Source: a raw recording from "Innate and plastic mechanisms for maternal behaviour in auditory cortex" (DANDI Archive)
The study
The authors image calcium in excitatory or inhibitory neurons of the auditory cortex of female mice while playing pure tones, recorded pup distress calls, or calls morphed in tempo. They ask how much of the cortex's sensitivity to pup calls is innate, and how experience with pups and oxytocin shape it.

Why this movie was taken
It is one of many recordings comparing animals and stages of pup experience; it was not chosen for what it shows and may be uneventful. NV32 is a C57BL/6 virgin female co-housed with a mother and litter, tested for retrieval every 12 hours and imaged here when she had just begun to retrieve pups. Excitatory neurons carry a calcium indicator (type not recorded); a cell brightens as calcium rises with firing. Pure tones in half-octave steps were played, but sound times are not stored. One grey panel: a 58.62 s excerpt (230 frames, about 0.26 s apart) from raw frames 834-1067 of 1450. A 5-frame (1.3 s) running mean and slight smoothing blur fast changes; fine flicker is photon noise. Motion and bleaching are uncorrected, contrast is fixed, scale is unknown, and the picture may be rotated or mirrored.

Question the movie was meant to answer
Do excitatory neurons in this field change in brightness while tones are played, and if so, which and when?

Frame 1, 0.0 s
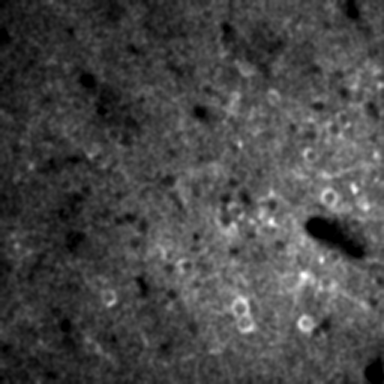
Excitatory neurons of auditory cortex turn the frequency-sorted input arriving through the thalamus into spikes. Each spike opens voltage-gated calcium channels, and the indicator brightens as calcium enters, then dims over roughly a second or so as pumps clear it. In auditory cortex generally, a given tone drives only a scattered minority of these cells, and unreliably, because inhibition keeps firing sparse. The recording asks which cells here respond to pure tones in a virgin female that has just begun retrieving pups, a stage when experience and oxytocin may be reshaping that balance.

Several cell bodies stand out as rings, including a touching pair and single cells on either side of a large vessel, because the indicator fills the cytoplasm but is excluded from the nucleus. The haze between them is neuropil, the mesh of dendrites and axons, with a few process-like streaks and small bright spots. Blood carries no indicator, so the vessel is a dark elongated gap; the smaller dark holes are probably capillaries, unlabelled cells or nuclei.

Most of the tissue looks dim, which fits sparse firing. One frame cannot separate activity from expression, though: the bright rings may simply hold more indicator. Their open nuclei argue against the nuclear filling seen in overexpressing, unhealthy cells.

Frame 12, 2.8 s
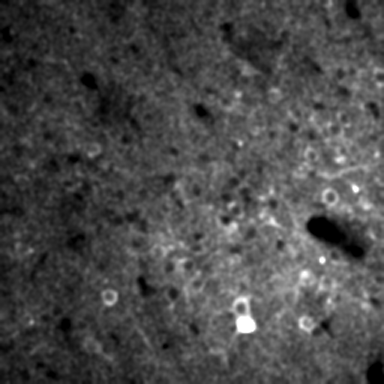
The lower neuron of the touching pair has fired, most likely a burst of spikes that let calcium in faster than its pumps could clear it. Its ring is steady until about 1.8 s, brightens by 2.3 s and is a solid disc by 2.8 s, when thin processes leading away from it also begin to stand out, probably its own dendrites loading with calcium. The partner against it changes little, so the event belongs to one cell, as sparse cortical firing predicts; tissue movement would hardly lift only one of the two. The nucleus disappears probably because light from the cytoplasm above and below it, with display clipping, swamps the gap, not because the indicator has entered. The running mean smears the onset, and with no sound times this could be a tone response or spontaneous firing.

Two small spots flanking the vessel fade after the start and return brighter together by 2.6 to 2.8 s. The ringed cells around them barely change, so they could be dendrites of one neuron firing, although the vessel's outline changes a little and a focus shift may contribute. Most other cell bodies show no comparable rise.

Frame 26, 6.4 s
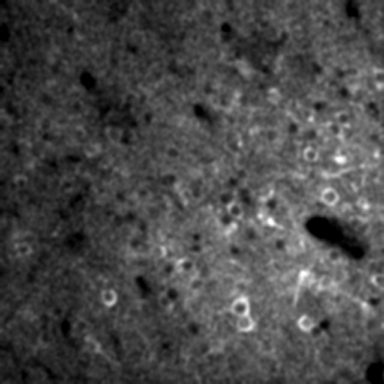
The lower neuron of the pair is clearing its calcium load, its firing having probably stopped or slowed while pumps and exchangers push calcium out of the cytoplasm. It stays a solid disc to about 4.6 s, its nucleus begins to reappear by 5.1 s, and by 6.4 s it is a ring no brighter than its partner. Thin processes running out from it are visible near 3.1 s and fade before the soma does, as calcium in slender dendrites would. Clipping hides the somatic peak, so the plateau may be continued spiking or the top of a large, slowly decaying transient. The returning nucleus supports the earlier reading that it was swamped rather than filled with indicator.

The partner stays nearly steady, and I see no clear transient in the other bright ringed cells.

By 3.1 to 3.3 s the two spots flanking the vessel are joined by fainter ones near its far end and below it, and all fade together by about 4.6 s. Nearby ringed cells keep their brightness, so a shared calcium event in the dendrites of one neuron explains the group better than a focus shift, though the vessel's outline does change. A separate compact spot above the ringed cell beside the vessel brightens by about 3 s and is still bright at 6.4 s, so it follows neither the spots nor the pair; it is probably another process.

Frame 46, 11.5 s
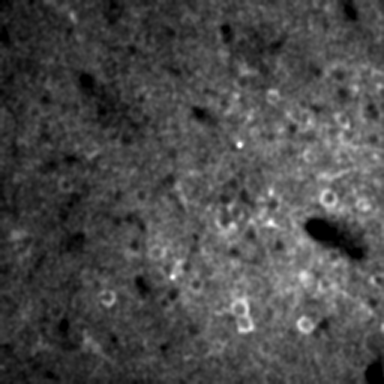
The lower neuron of the pair has fired a second time and recovered, so it is repeatedly active while its partner stays nearly steady. Its ring thickens by 7.2 s, is a solid disc from about 7.4 to 9.5 s, shows its nucleus again by about 10 s and is back to a ring near its starting brightness by 10.8 s. Recovery after both events argues against damage-related calcium overload. The onsets are about 5 s apart; that could reflect a regular sound schedule, a preferred tone returning or spontaneous bursts, and two events without sound times cannot decide. This event looks about as long as the first or slightly shorter, though clipping hides both peaks.

A neuron cut off by the edge of the field, beyond the vessel's far end, shows a faint ring from about 6.4 s that dims within a second or two. It may have fired weakly, but so faint a change could also be focus.

Two small spots appear by 11.5 s, one amid the neuropil and one near a small vessel. The tissue shifts at the same moment, the process below the large vessel loses its tail and a ringed cell above it fades, so a focus change may have brought them into view; local dendritic calcium remains possible. The other bright ringed cells show no clear transient.

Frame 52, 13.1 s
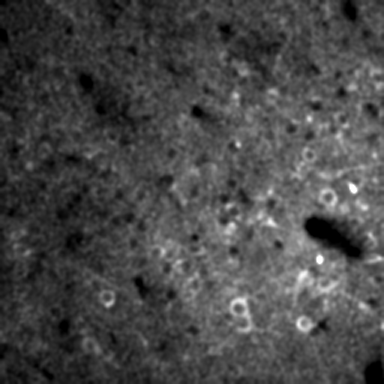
A neuron near the opposite edge of the field from the large vessel has probably fired weakly, brightening to a partial ring by about 12.3 s and fading by 13.1 s. Two spots, one amid the neuropil and one near a small vessel, are bright over the same second, and a process below the large vessel and a streak beyond its far end light up with them at about 12.3 to 12.8 s. The tissue shifts slightly during this second, so focus may contribute, but the change is almost entirely brightening of a few structures, which favours calcium.

Then another group takes over. The two spots flanking the large vessel brighten intensely by 12.8 s, with fainter ones near them. These are the spots that were bright at 2.8 s, again flaring together while the nearby ringed cells stay steady, which is what dendrites of a single active neuron would do. In other cortex, sibling tuft branches of one pyramidal cell carry almost identical calcium signals (PMC6974354).

The lower cell of the pair stays quiet after its second event, now a dim, partly open ring beside its steady partner. It was a solid disc when the spots flared at 2.8 s, so its first event was independent of whatever lights them. The cells on either side of the large vessel also hold nearly steady.

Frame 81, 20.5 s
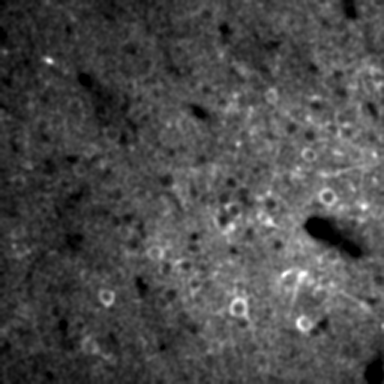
The lower neuron of the pair has probably fallen silent, letting pumps bring its calcium down to a low resting level. Its open ring dims at 14.3 s and is nearly lost in the neuropil from 15.6 s, although the dark gap where its nucleus should sit persists and its partner stays bright. That makes a loss of calcium more likely than a complete loss of focus, and it suggests the ring still held residual calcium when the movie began and between its bursts.

Elsewhere a different neuron is probably firing repeatedly. The spots around the large vessel fade by 15.6 s and flare again together from 17.4 to 18.9 s. At least five light up in the same pattern, with two more faint ones far across the field, while ringed cells, fibres and dark holes show no matching change. The tissue jerks sideways just before, at about 17.2 s, yet the flare outlasts the jerk, so dendrites of one active neuron are likelier than movement through focus.

By 19.7 s a curved rim or process appears beside the soma below the vessel, and it is brightest at about 20.5 s, when a distant spot also lights up. Their surroundings stay largely as they were, which favours local calcium over refocusing, though a shift in depth cannot be excluded. The bright ringed cells show no clear transient.

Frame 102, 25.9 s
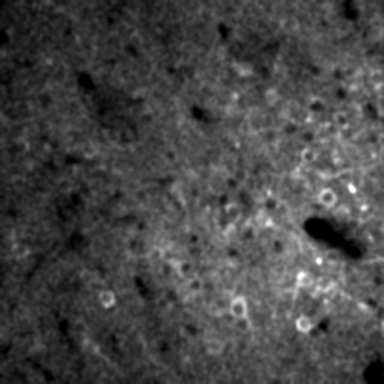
A second neuron, the cell body at the top of the process below the large vessel, has probably fired and begun to clear its calcium. It fills in from 22.3 s, is a nearly solid body at 23.0 to 24.1 s and brighter than at any earlier time, fades by 25.1 s and is a dimmer, partly open ring by 25.9 s. The process appears to join this soma, so it may be one of its dendrites.

The surrounding tissue holds a steady plane through the rise, with dark holes and neighbouring rings unchanged, so calcium explains the brightening better than focus. The spots around the vessel keep their own timetable: a weak flare at about 22.0 to 22.5 s, almost nothing by 24.1 s, and a strong new flare by 25.9 s just after the soma has dimmed. They therefore belong to some other active neuron rather than to this soma.

The curved rim beside the soma and the distant spot that accompanied it have both faded by about 22 s. The rim does not return at 24.1 s, which fits a brief calcium signal better than a structure that comes and goes with depth. The lower neuron of the pair stays dim and its partner steady.

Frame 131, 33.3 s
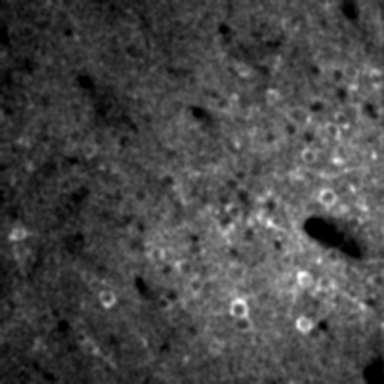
A neuron far from the vessel, at the opposite edge of the field, has probably just begun to fire. It is lost in the neuropil through 32.0 s, then stands out by 33.3 s as a bright body with a dim centre and hints of short processes. Onset within about a second fits calcium entry, but the vessel's far end narrows and the process below it fades in the same step, so refocusing could also have revealed this cell.

The soma atop that process has probably fired again, more modestly. Its body is partly open at 27.1 s, fuller by 29.7 and 30.7 s, and still well filled at 33.3 s. The vessel spots, by contrast, are bright at 27.1 s and gone by 28.4 s, so the soma again does not follow them.

A compact spot above the ringed cell beside the vessel brightens by 30.7 s and weakens by 33.3 s; dendritic calcium or focus could explain it. The lower neuron of the pair stays dim beside its bright partner, so its silence has lasted well over ten seconds.

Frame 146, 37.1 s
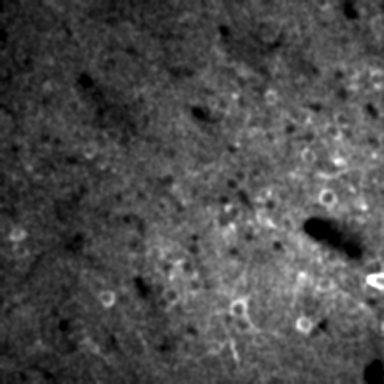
A neuron beyond the vessel's far end, cut off by the edge of the field, has probably fired an intense burst. It is absent at 36.3 s, shows as a faint ring at 36.6 s, and by 37.1 s is a display-saturating, tapered body around a dark centre, probably its nucleus. The tissue shifts by a small fraction of a cell width as it brightens, but equal shifts at about 26 and 33 s did not reveal the cell, which favours calcium entry. A thin process below the touching pair lights up at the same time.

The spots around the vessel flare together once more from 33.5 s and fade after about 35 s. They stay weak at 37.1 s despite a similar tissue position and vessel outline, as dendrites of one intermittently active neuron would.

The neuron at the opposite edge fades from 33.8 s and is near its resting level by about 35.5 s, a fall no faster than calcium clearance allows. By 37.1 s it is bright again, so it has probably fired a second time, in step with the neuron at the field's edge.

The soma atop the process dims by 37.1 s, probably clearing calcium, while the lower neuron of the pair stays quiet.

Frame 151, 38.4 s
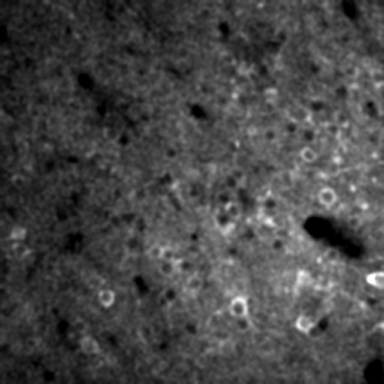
Two neurons at opposite edges of the field are loaded with calcium together, so both have probably fired strong or prolonged bursts. The one beyond the vessel's far end stays at or near display saturation through 38.1 s and its rim thins slightly by 38.4 s, perhaps the start of clearance; clipping hides whether spiking continues. Its dark centre persists, consistent with a nucleus that excludes the indicator. The one at the opposite edge reaches its brightest yet at about 37.9 s, a nearly solid disc, brighter than in its event at 33 s. A compact spot near a small vessel, also bright at 11.5 to 12.5 s, brightens in the same second.

A shared drive, such as a common sensory input or a change in arousal, could make distant cells fire together. Tissue movement is the alternative, but the main change here is brightening of a few structures while the ringed cells and the large vessel stay in place.

A process below the touching pair fades from 37.6 s and is lost by 38.4 s, and the compact spot above the ringed cell beside the vessel shrinks. The soma atop the process looks slightly broader without clearly brightening. The lower neuron of the pair remains dim beside its bright partner.

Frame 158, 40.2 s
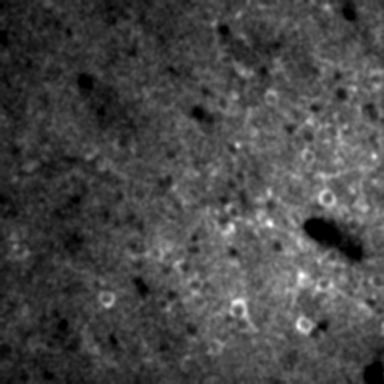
The neuron at the field's edge is clearing its calcium, its burst having ended. Its rim thins from 38.7 to 38.9 s, is a faint ring at 39.4 to 39.7 s, and by 40.2 s little remains but the dark gap of its nucleus, still in the same place. Because that outline stays put while its cytoplasm dims, the cell has probably lost calcium rather than left the imaged plane. The fall takes well over a second, as slow as clearance in the clearest somatic events here, so it is not too quick for pumps, although the tissue does shift slightly at about 40 s and focus may contribute. The neuron at the opposite edge fades over the same period and is near its resting level by 40.2 s.

Other structures change more subtly. Dark holes soften, a ring appears beside the soma atop the process, and the ringed cell beside the vessel gains a thin stalk, perhaps a dendrite, running toward a fibre. That soma becomes more compact and its tip brighter, but refocusing could explain this. The lower neuron of the pair stays dim, while its partner's rim brightens only modestly.

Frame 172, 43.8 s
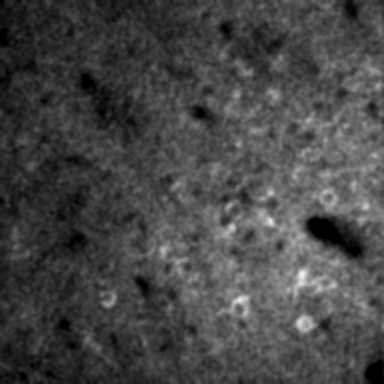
No neuron shows a convincing calcium transient here, as sparse cortical firing would allow even while tones play. The ringed cells stay nearly constant to about 42.5 s. The lower neuron of the pair remains dim under its bright partner, so it has been quiet for nearly half a minute.

Between 43.3 and 43.8 s the tissue probably moves through focus. The ringed cell above the vessel dims, the process below the pair is lost and many dark holes blur together across the whole field. In that step the ringed cell below the vessel becomes an evenly filled disc. Its rim does not brighten, so the optical plane has probably slid off its nucleus onto the cytoplasm capping it; a small calcium rise cannot be excluded.

This shows what a real loss of the plane looks like here: many structures dim and blur at once. It also shows that loss of the nuclear gap alone is weak evidence of firing. The filling of the soma atop the process at 23 to 24 s was different, because that cell brightened while its surroundings held steady. The lower pair neuron's early events are better supported still, because it brightened strongly beside a steady partner.

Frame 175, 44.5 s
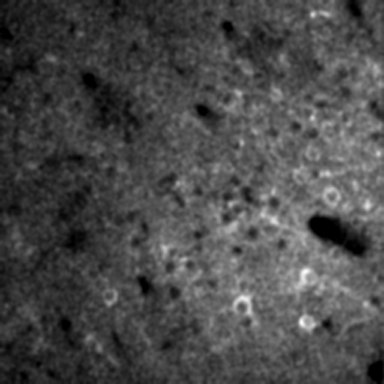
The tissue has probably been jolted, and no neuron shows a clear new calcium transient. By 44.5 s the ringed cell above the large vessel has regained a crisp, brighter rim, dark holes across the neuropil have sharpened, and faint rings and fibres have emerged. The whole field has also moved sideways by about a fifth of a cell-body width. Changes shared by so many structures within 0.7 s fit movement better than coordinated firing.

The cell below the vessel begins to show an off-centre nuclear gap again, supporting the view that its filled disc was cytoplasm capping the nucleus. The soma atop the process also opens into a ring as its tail fades, so its shape depends on depth. It does not brighten as it changes, which sets this apart from its filling at 23 to 24 s.

The pair's lower neuron stays dim around a clearer nuclear gap, so defocus alone does not explain its dimness. A bright arc appears by 44.3 s beside a small vessel at the field's edge, a cell rim or process that either entered the plane with the jolt or gained local calcium.

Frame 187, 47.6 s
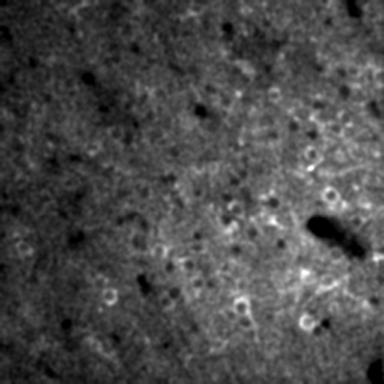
Dendrites of at least one active neuron have probably carried a calcium event. From about 46.3 to 47.4 s a set of thin fibres lights up together across a patch of neuropil far from the large vessel, then is gone by 47.9 s. The bodies and dark holes around them do not change in step, so firing that spread through one cell's branches explains them better than refocusing.

A second set follows. By 47.6 s a bright spot appears below a small ringed cell, a streak beyond the vessel's far end, and a long branching process beside the soma at its near side. The streak and the branching process were also lit together at about 12.5 s, and again nothing dims elsewhere, so these are probably branches of another single neuron.

The tissue is meanwhile drifting back from its jolt. The ringed cell below the large vessel opens from a nearly filled disc into a ring around a clear nucleus, supporting the view that its disc was cytoplasm capping the nucleus. The soma atop the process is a ring to about 45.6 s, then shrinks to a compact cap, so the plane has probably left its nucleus for its edge. The arc at the field's edge is gone by 46.1 s, soon enough for either calcium clearance or movement.

The pair's lower neuron stays dim while a thin process sharpens below it, and no ringed neuron shows a convincing rise.

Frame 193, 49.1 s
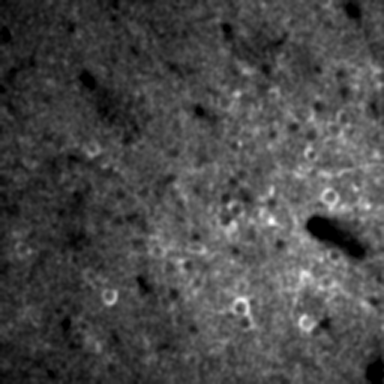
The second set of lit dendrites is clearing its calcium, and no cell body shows a convincing transient. The spot below the small ringed cell, the streak beyond the vessel's far end and the branching process beside the soma all hold to about 48.4 s. They then fade in step, from 48.6 s, and are essentially gone at 49.1 s. Branches of one neuron would clear together like this. The vessel's far end broadens and darkens a little at the same time, so a small change of depth may add to the loss, but the ringed cells and dark holes nearby do not fade with them. The branches' own cell body is not identified.

As the branching process dissolves, a faint ring shows where it had crossed, beside the soma atop the process; it is probably a neighbouring cell body that was masked by the brighter branch. Another faint ring sharpens against the vessel wall.

The ringed cell above the vessel becomes crisper without clearly brightening. The pair's lower neuron remains dim under its bright partner, so I see no sign of renewed firing.

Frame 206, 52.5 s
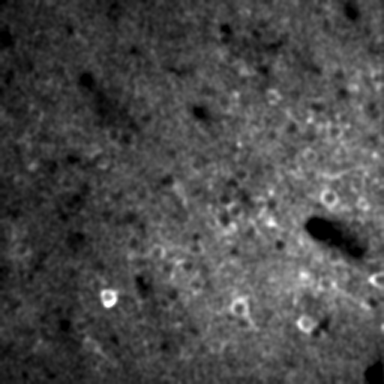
An isolated ringed neuron far from the large vessel has probably fired a burst, with calcium entering its cytoplasm faster than pumps can remove it. Its open ring is nearly steady to about 51.2 s, thickens by 51.5 s, and by 52.0 s part of its rim is at display saturation; it stays bright at 52.5 s. The whole rim brightens while the nuclear gap dims only partly and never closes, which a slice through the cap of the cell would not explain. The tissue does shift slightly at this time, but most other ringed cells hold steady, so this is among the better-supported events. Without sound times, its link to a tone stays open.

Just before, from about 50.4 to 51.7 s, a short bright process lights up near the field's edge, far from this cell, and fades; it may be a dendrite of an unseen neuron.

By 52.5 s the neuron cut off by the field's edge brightens again beyond the vessel's far end, in the same place as at 37.1 s. The tissue's shift looks too small to carry it in, so renewed firing is likely, although the vessel's far end softens in the same step and refocusing may contribute.

The pair's lower neuron remains quiet.

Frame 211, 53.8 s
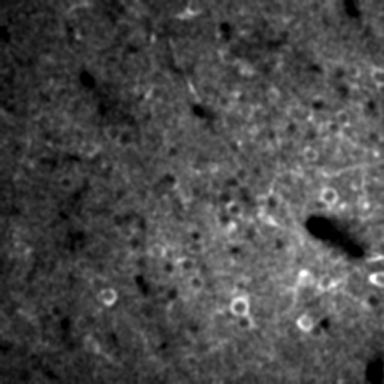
The isolated neuron far from the large vessel is clearing its calcium now that its burst has probably ended. Its bright rim dims steadily from 52.7 s and is an ordinary open ring by 53.8 s, its nuclear gap clear again. The cell keeps its outline and position, so defocus alone would not explain the loss. A rise and fall within about two seconds supports real firing.

Other activity peaks as it fades. The neuron at the field's edge remains at or near saturation through 53.8 s. The set of thin fibres far from the vessel that lit up together at 46 to 47 s lights up again, in the same pattern, from about 53.0 s. The streak beyond the vessel's far end and the process beside the soma, the pair of branches last seen at 48 s, return at the same time. Two separate dendritic groups repeating their own patterns, while dark holes and most ringed cells hold still, point to several neurons firing close together, perhaps from a shared input or a change in arousal. A small tissue shift at about 52.5 s leaves some room for refocusing.

The upper neuron of the touching pair brightens modestly; the lower one stays dim.

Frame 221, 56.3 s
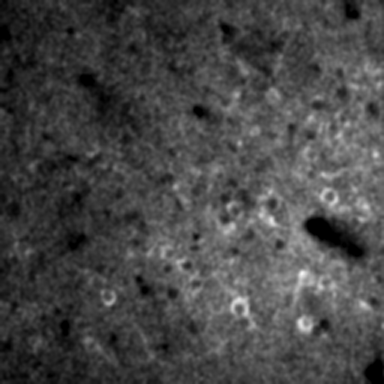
The neuron at the field's edge is most likely clearing its calcium. Its saturated rim is dimmer by 54.3 s, a faint ring in the same place at 54.5 s and largely lost by about 55.0 s. The fall takes about two seconds, longer than the running mean alone would smear an instant loss, and the cell fades without sliding away. The streak near it and the fibres far across the field fade by 54.3 s too, as groups of dendrites would after firing at nearly the same time. A small focus change may contribute.

A tissue shift probably follows between 55.8 and 56.3 s: the long fibre above the vessel breaks up, a small ringed cell near it blurs, and a faint ring against the vessel wall is lost. Here many structures soften together, which is what movement looks like in this field.

The isolated neuron that fired at 52 s stays an open ring, consistent with calcium near its earlier level and no new burst. The lower cell of the touching pair also stays dim, and no ringed neuron shows a new transient.

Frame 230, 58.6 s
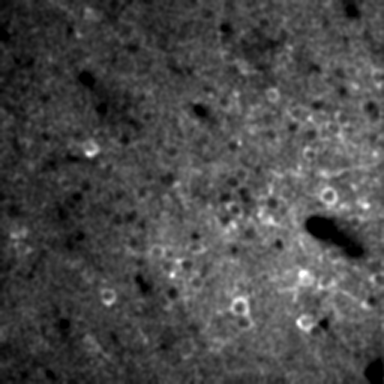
A neuron beside a small vessel, well away from the large one, has probably begun to fire as the excerpt ends. It is only a faint arc through about 58.1 s, but by 58.4 s it is a bright partial ring, and it stays bright at 58.6 s. Many dark holes, faint rings and fibres sharpen over the interval, so the tissue is settling after its shift. However, much of that sharpening is visible by 57.9 s, before this cell lights up, which favours calcium entry. Its clearance is not recorded.

A compact spot near several small rings emerges at 57.1 s, is intense at 57.3 to 58.4 s and weakens by 58.6 s. It lit up in the same place at about 12 and 38 s, and nearby rings stay sharp as it fades, so repeated dendritic calcium is likely. The neuron at the edge opposite the large vessel also brightens modestly by 58.4 s, as it did with this spot at those earlier times, which hints at a shared input or state change reaching both.

The pair's lower neuron remains dim around a clear nucleus. Its early events and the isolated neuron's burst at 52 s remain the best evidence of somatic firing; without sound times, neither can be tied to tones.

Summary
Excitatory neurons of auditory cortex convert thalamic and local input into spikes. Calcium enters with each spike and is then pumped out, so the indicator brightens briefly. Here most ringed cells stayed nearly steady for 58.6 s, but a scattered minority of cells and dendrites were clearly active. The lower neuron of a touching pair fired at 2.3–5.6 and 7.2–10.2 s, its processes lighting up during the first event, then stayed dim from 15.6 s beside a bright partner. An isolated neuron far from the large vessel brightened at 51.5–52.7 s and recovered by 53.8 s. The neuron at the field's edge (about 37–39 and 52.5–54.5 s), the one at the opposite edge (33, 38 and weakly 12 s) and the soma below the vessel (23–24 s, weaker at 31 s) probably fired too. Groups of spots or fibres repeatedly flared together, probably dendrites of single neurons. The tissue also moved, most clearly at 43.5–45 s, when the whole field blurred and shifted.

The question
Yes for activity; not settled for tones. The best cell bodies are the lower pair neuron and the isolated neuron, each brightening strongly while nearby or comparable cells held steady. The edge neuron, its counterpart at the opposite edge and the soma below the vessel are probable, because tissue in a similar position at other times did not show them so bright; small shifts at some onsets keep this short of certain. The cell beside the small vessel lit up at 58.4 s, with its recovery unrecorded. Five spots around the large vessel flared together near 3, 13.5, 18, 26.5 and 34 s, and more weakly at 22 s. Sound times are missing, so no single event can be called tone-evoked. The movie says nothing by itself about pup experience.

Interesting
1. Sets of small spots or thin fibres repeat as groups: five spots around the vessel, fibres far from it (46–47 and 53–54 s), and a streak with a branching process (12.5, 48 and 53.5 s). Each probably belongs to one neuron, since sibling tuft branches of a pyramidal cell share calcium signals in visual cortex (PMC6974354). During the flares few or no structures dim, unlike the blur at 44 s. Confidence is moderate. Tracing them in a z-stack, then fast multi-plane imaging, would show whether each set shares a cell.

2. The neuropil brightens with a weak rhythm of about 5.1 s, and many events begin near the same point of it, including the lower pair neuron's two bursts. Two other mice hearing the same kind of tones show the same period and nearly the same timing relative to the start of recording, while a pup-call recording from this mouse shows no clear 5.1 s rhythm. A regular tone schedule driving part of the activity would explain this. Confidence is low to moderate, since the rhythm is marginal in this excerpt alone. Aligning the traces to stored tone triggers would test it.

3. The lower pair neuron fell below its starting brightness after two events and stayed dim, still so at 58.6 s. It may have begun with residual calcium from earlier firing, then adapted or been inhibited. Confidence is moderate, since a small depth change could dim it. Volumetric imaging with a calcium-insensitive red marker, aligned to tone times, would test this.

